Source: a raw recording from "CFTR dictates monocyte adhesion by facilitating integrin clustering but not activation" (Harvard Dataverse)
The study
The authors ask how the cystic fibrosis channel CFTR affects monocyte adhesion and integrins. The archive holds flow-chamber recordings from three days, with or without the chemokine CCL2 and with 0, 10 or 50 µM CFTR inhibitor.

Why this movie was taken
It is one of many fields recorded to compare these conditions; it was not chosen for what it shows and may be uneventful. Condition: CCL2 plus 50 µM CFTR inhibitor (compound and timing not recorded); no addition during the movie is recorded. Cell source is not recorded for this assay (human blood monocytes elsewhere in the study). The paper describes a chamber coated with P-selectin and ICAM-1. Single transmitted-light view with DIC-like relief; no fluorescence, so integrins cannot be seen. Dark bands at top and bottom appear to be channel walls. Flow is right to left (inferred); shear stress and time since perfusion began are unknown. 512 x 512 px, about 0.97 µm per pixel (inferred); 30 raw frames, 0.1 s apart (inferred), 0 to 2.9 s; fixed contrast, no registration. 'Adherence' names the assay, not each cell's behaviour.

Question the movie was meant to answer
Under flow, how do monocytes with CCL2 and CFTR inhibitor behave at the coated surface, and which, if any, stay in place during this short recording?

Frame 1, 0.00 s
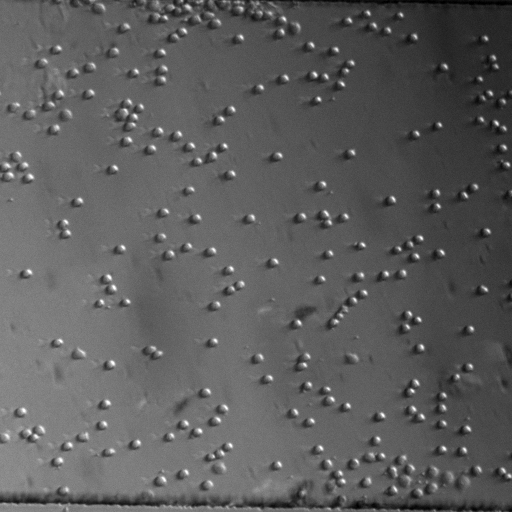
Monocytes here are being tested on a surface that mimics inflamed endothelium. Normally, PSGL-1 on a monocyte's microvilli forms fast, reversible bonds with P-selectin, so the cell is slowed and rolls under shear. CCL2 then signals through CCR2, and inside-out activation shifts β2 integrins such as LFA-1 to a high-affinity state that grips ICAM-1 and arrests the cell. The study asks whether CFTR, an anion channel, influences that step; these cells have CCL2 plus inhibitor. Integrin state is invisible here, so it can only be inferred from whether cells resist flow.

Well over a hundred cells already lie at the surface, so capture or settling came before recording began. Most are compact spheres roughly 10 µm across and in similar focus, with few flatter ones, so there is little sign of the spreading that can follow firm arrest. Many sit singly, others in pairs, small groups and short strings, which may reflect capture of passing cells by bound ones or simply clumping. Crowding along parts of both walls probably reflects slower flow there. The faint wisps on the inferred downstream side of some cells are not good evidence of tethers, which normally extend upstream. A single frame cannot separate arrested cells from rolling ones; displacement over the next 2.9 s can.

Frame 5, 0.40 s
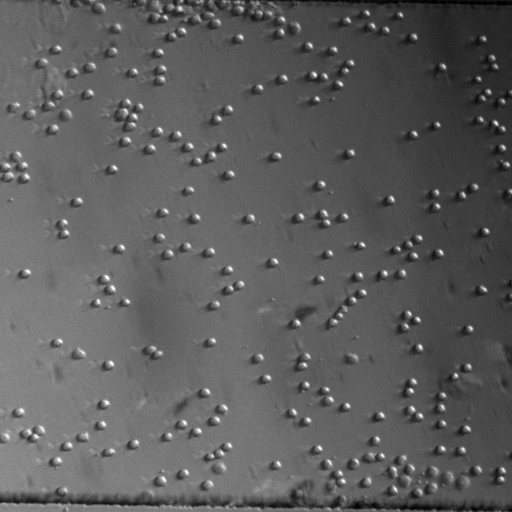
Most monocytes seem to be rolling slowly rather than arrested. Across the field, round cells shift downstream by roughly 0.5-2 µm in 0.4 s, or about 1-5 µm/s, while marks on the surface stay fixed, so this is not stage drift. Cells simply carried along near a wall usually travel far faster at typical assay shear, so something is braking these ones. P-selectin bonds that break at the rear and re-form at the front are the likely brake, although shear is unknown and rotation is not yet clear.

Grip varies from cell to cell and can fail abruptly. Below the crowded upper wall, one monocyte creeps under 2 µm, then slips 6-7 µm between 0.30 and 0.40 s, at least 60 µm/s. A second, inside that crowd, also advances about 8 µm, half of it in the same 0.1 s, and near the lower wall a third slips about 5 µm between 0.10 and 0.20 s. Each probably hung on few bonds that broke together. Several broader, flatter cells do not measurably move, as expected if integrins hold them on ICAM-1, though 0.4 s cannot prove stable arrest. Slow rolling despite CCL2 would fit integrins that are incompletely activated or poorly clustered, but this field alone cannot attribute that to CFTR inhibition.

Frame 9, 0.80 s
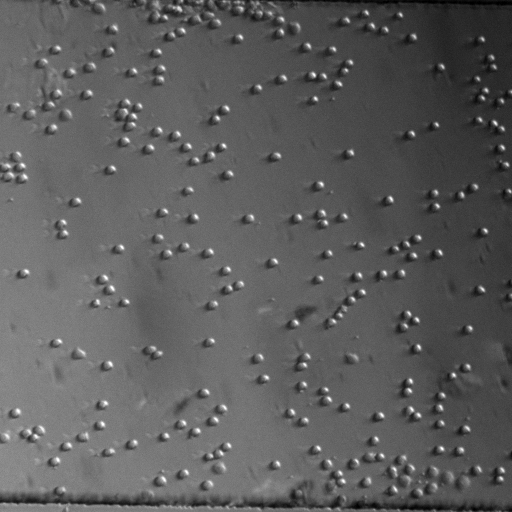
The monocytes are braked against a fast stream. Between 0.40 and 0.60 s a faint, out-of-focus streak, probably a free-flowing cell or particle above the surface, crosses the whole field downstream at about 3 mm/s. Most round cells meanwhile move about 1-2 µm in 0.4 s, roughly a thousand times slower, and the quickest cover 3-3.5 µm. The streak's height is unknown, so it does not give the shear at the surface, but stagnant flow cannot explain the slow cells and adhesive bonds probably do.

The difference between neighbours also points to bonding rather than flow. In mid-channel, toward the lower wall, one round cell stays put while another only some 20 µm away advances 2-3 µm. Cells this close should feel similar shear, so they probably differ in how many P-selectin bonds they hold, or in whether integrins have engaged ICAM-1.

The flatter cells still have not measurably moved over 0.8 s, which strengthens the case for firm adhesion. Several compact cells also hold position, so lack of spreading does not mean lack of grip: arrest normally precedes spreading, though these may only be pausing between bond ruptures. Some close neighbours change spacing, so they move independently rather than as bound clumps. I see no clear detachment or fresh capture.

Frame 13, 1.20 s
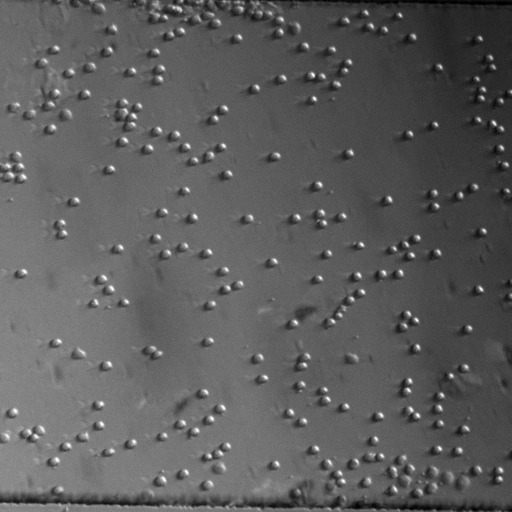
The monocytes keep up slow, adhesive movement, with no sign of a switch to general arrest. Most round cells again advance about 1-2 µm in 0.4 s, while the fastest cover roughly 4 µm, or 10 µm/s. In the downstream part of the field near the lower wall, one cell advances about 4 µm and a neighbour about 20 µm away only about 1 µm. The faster cell's advance is spread over the interval rather than made in one jump, as expected if several weak bonds share the load and turn over continuously.

One mid-channel cell now gives direct evidence of turning. A small body attached to its flank has advanced about 4-5 µm since the start while the cell advanced nearly 7 µm, so the body has swung from the cell's downstream side toward its middle. A cell that rolls carries its lower surface back in just this way; simple sliding would keep the body in place.

Flatter cells, an oval cell paired with a rounder one, and several compact cells still show no measurable movement. Single P-selectin bonds usually last about a second or less under load, so cells that hold for 1.2 s probably have several bonds or integrin support; nonspecific sticking is also possible. No cell visibly spreads or detaches. With the fast stream already seen, weak flow is an unlikely reason for the slowness.

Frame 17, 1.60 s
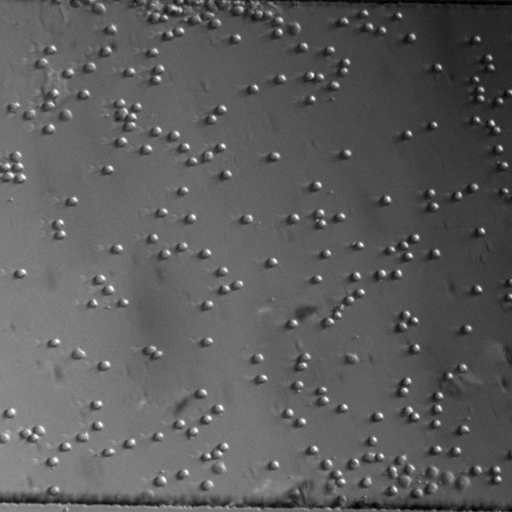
The monocytes keep rolling slowly, each at its own pace, with no visible general shift toward arrest. Most round cells again advance about 1-2 µm downstream in 0.4 s, and the quickest reach 4 µm or so, about 10 µm/s. In the upstream part of the field near the lower wall, three cells in a short column advance roughly 2, 1 and 3 µm. Such close neighbours probably meet similar flow, so the number or turnover of their P-selectin bonds likely differs.

In an upper downstream group, one round cell slips nearly 3 µm while a larger neighbour holds still, so touching or near-touching cells are not locked together. The flatter cells, the oval-and-round pair and several compact cells near the lower wall remain in place. Holding here favours several bonds or integrin–ICAM-1 grip, though nonspecific sticking is still possible. I see no spreading; any effect of CFTR inhibition needs the comparison fields.

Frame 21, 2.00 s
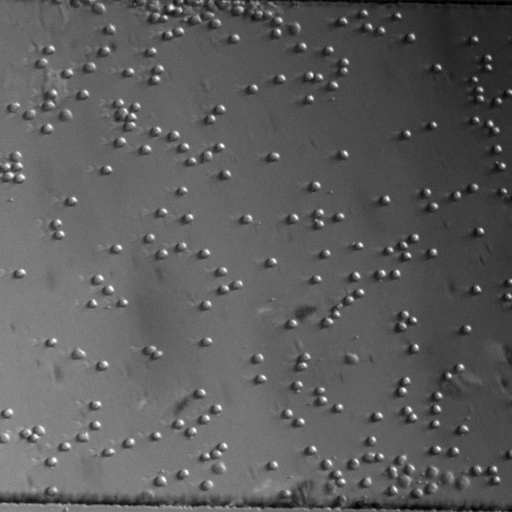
The monocytes continue their slow rolling, still without a visible shift toward arrest, but one abruptly breaks free of its hold. Beside debris at the lower wall, a round cell that lay partly hidden there slips about 6 µm downstream between 1.60 and 1.70 s, at least 60 µm/s, then slows at once and ends nearly 9 µm on by 2.00 s. It had been creeping or nearly still before, so its last load-bearing bonds probably broke together and new ones caught it within a cell diameter. This cell was already at the surface, so it is not a new capture.

Most round cells again advance about 1-2 µm in 0.4 s, and other quick ones cover roughly 4 µm. In mid-channel toward the upstream side, one cell slips about 4 µm past a neighbour only some 13 µm away that moves less than 1 µm. At that spacing shear should be nearly equal, so the slower cell probably holds more P-selectin bonds or some integrin grip.

The flatter cells, the oval-and-round pair and a small cluster near the lower wall still hold. Holding through 2 s makes a brief pause between bond ruptures less likely, and integrin–ICAM-1 adhesion or nonspecific sticking more likely. No cell visibly spreads.

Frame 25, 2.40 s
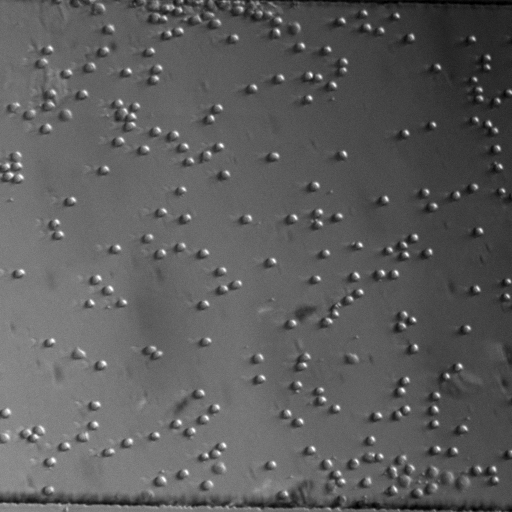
One monocyte briefly loses its hold and is quickly caught again, showing how much braking the bonds normally provide. In the downstream-lower pairs on the upstream side of the field, the cell sitting just behind its neighbour barely moves at first. It then slips past it, blurred by its own motion at 2.20 s, and sits on the downstream side by 2.30 s. That is roughly 12 µm in 0.2 s or less, at least 60 µm/s, followed by slow movement again. Probably its last load-bearing P-selectin bonds broke together and new ones formed within about a cell diameter; contact with the neighbour may have helped stop it. The neighbour moved only about 2 µm.

The stream overhead is still fast: a second faint, out-of-focus streak crosses the field at about 3 mm/s around 2.30-2.40 s, so the flow has not slackened noticeably. Other round cells still advance about 1-2 µm, the quickest about 4 µm. The flatter cells and the oval-and-round pair hold, consistent with integrin grip or nonspecific sticking.

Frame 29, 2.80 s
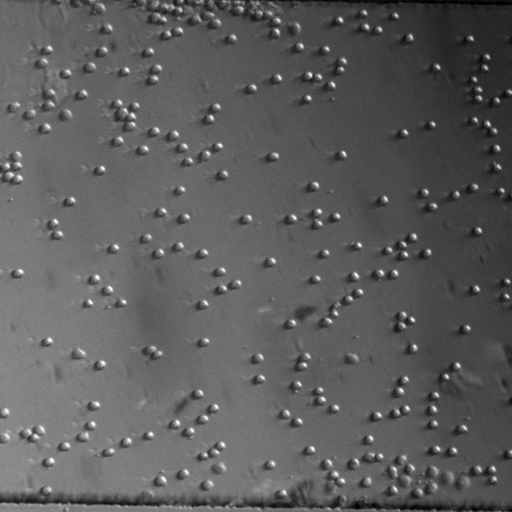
The monocytes keep rolling slowly, and one shows how uneven that motion can be. In the loose row toward the lower wall, a round cell is nearly still until 2.60 s, then advances about 6 µm in the next 0.2 s, roughly 30 µm/s, while the next cell downstream moves only 1-2 µm. Its rear P-selectin bonds probably gave way faster than new ones formed, but its speed stays below that of the earlier 60 µm/s slip, so some bonds may still have been braking it. Unlike the smoothly advancing cell described at 1.20 s, this one probably depended on few bonds.

Most other round cells advance about 1-2 µm. The flatter cells, the oval-and-round pair and the small downstream cluster near the lower wall still hold, so a minority has now resisted flow for 2.8 s, consistent with integrin-ICAM-1 grip or nonspecific sticking. No cell visibly spreads or leaves the surface. Whether CFTR inhibition keeps most cells rolling cannot be judged without the comparison fields.

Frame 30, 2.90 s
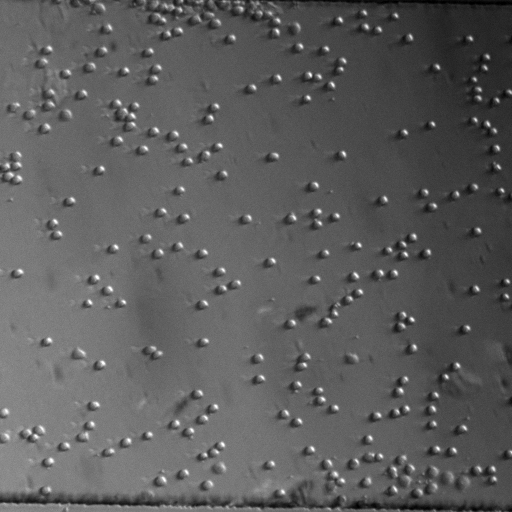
The monocytes end the recording as they began, most still creeping downstream and a minority holding. In this last 0.1 s most round cells advance no more than about 0.5 µm, close to the measurement limit but in line with their earlier pace. One cell beside the debris at the lower wall moves about 1.5 µm, roughly 15 µm/s. It is the cell that slipped free there after 1.60 s, and it still looks weakly held, perhaps by few P-selectin bonds.

Over 2.9 s, most cells behave as if fast bond turnover brakes them without stopping them. Rolling is supported directly in a few cells, where a small attached body fell behind the advancing cell and passed from its downstream side toward its middle; for the rest it remains an inference. The flatter cells, the oval-and-round pair and a few dozen compact cells, together roughly a quarter of those followed, stay put, as expected with integrin–ICAM-1 grip or nonspecific sticking. No cell visibly spreads. Persistent slow movement despite CCL2 would fit integrins that are not fully active or not well clustered; monocytes lacking CFTR are reported to have a clustering rather than an activation defect (PMC13685610). Linking this field's behaviour to CFTR inhibition requires the matched fields without inhibitor.

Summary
Monocytes brake on this surface in two ways. PSGL-1 normally forms short-lived bonds with P-selectin that allow slow rolling, and chemokine-activated β2 integrins grip ICAM-1 to stop the cell. The cells were already attached at 0.00 s. Through 2.90 s most crept downstream at about 1-5 µm/s, typically ending about 5-10 µm from where they began and at most a little over 20 µm. Two faint streaks, probably free-flowing cells or particles above the surface, crossed at about 3 mm/s, so the slow cells were strongly braked. Neighbours moved at different rates, so bond number or turnover probably differed between cells. Motion was sometimes jerky: cells slipped 6-7 µm in 0.1 s before 0.40 s and after 1.60 s, one slipped about 12 µm between 2.10 and 2.30 s before being caught again, and another jumped about 6 µm after 2.60 s. Roughly a quarter of the cells followed held throughout, a few dozen of them compact and the rest flatter. I saw no clear spreading, detachment or fresh capture from the stream, and no general shift toward arrest.

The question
The movie describes behaviour well: comparing 0.00 s with 2.90 s shows that most monocytes shifted downstream while surface marks stayed fixed, and the frames at 0.80, 1.60 and 2.40 s show steady, uneven progress. The cells that stay in place are the flatter ones, the oval-and-round pair, and scattered or grouped compact cells, many near the lower wall. Rotation could be followed in a few cells that carried a small attached body, so rolling is supported there and inferred elsewhere; 2.9 s is too short to prove lasting arrest.

The movie alone cannot say whether CFTR inhibition matters, but fields from the same day help. With CCL2 and no inhibitor, about nine in ten tracked cells held in two fields, against about a quarter here and a third in another inhibitor field; without CCL2 or inhibitor about 6-7% held in two fields. Fast streaks of similar speed cross the fields with CCL2 alone, so a large difference in flow is unlikely. The pattern fits inhibition weakening CCL2-induced arrest, though it is one day and few fields. Which integrin step fails cannot be seen; in monocytes lacking CFTR, clustering rather than activation is reported to be defective (PMC13685610).

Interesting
Two moving cells slowed as they reached a stationary group at the downstream edge. One covered about 6 µm by 0.80 s, then only about 1-2 µm per 0.8 s. Cell-cell bonds, perhaps L-selectin with PSGL-1, or sheltering from flow could explain this. Confidence is low to moderate, with two cells in one group; L-selectin blockade and longer recordings would test it.

Holding cells are frequent near the lower wall, yet one cell close to that wall moved about 17 µm in 2.9 s. Slower flow alone therefore may not explain holding; patchy coating or differences between cells could. I am confident of the motion, less so of the cause. Bead velocities and labelled ICAM-1 would help.

Many holding cells stayed round. They may be newly arrested before spreading, unable to spread, or stuck nonspecifically. Confidence that they held is high, but the cause is open. Minutes-long imaging, β2-integrin blockade, EDTA and activation-reporter antibodies could separate these.

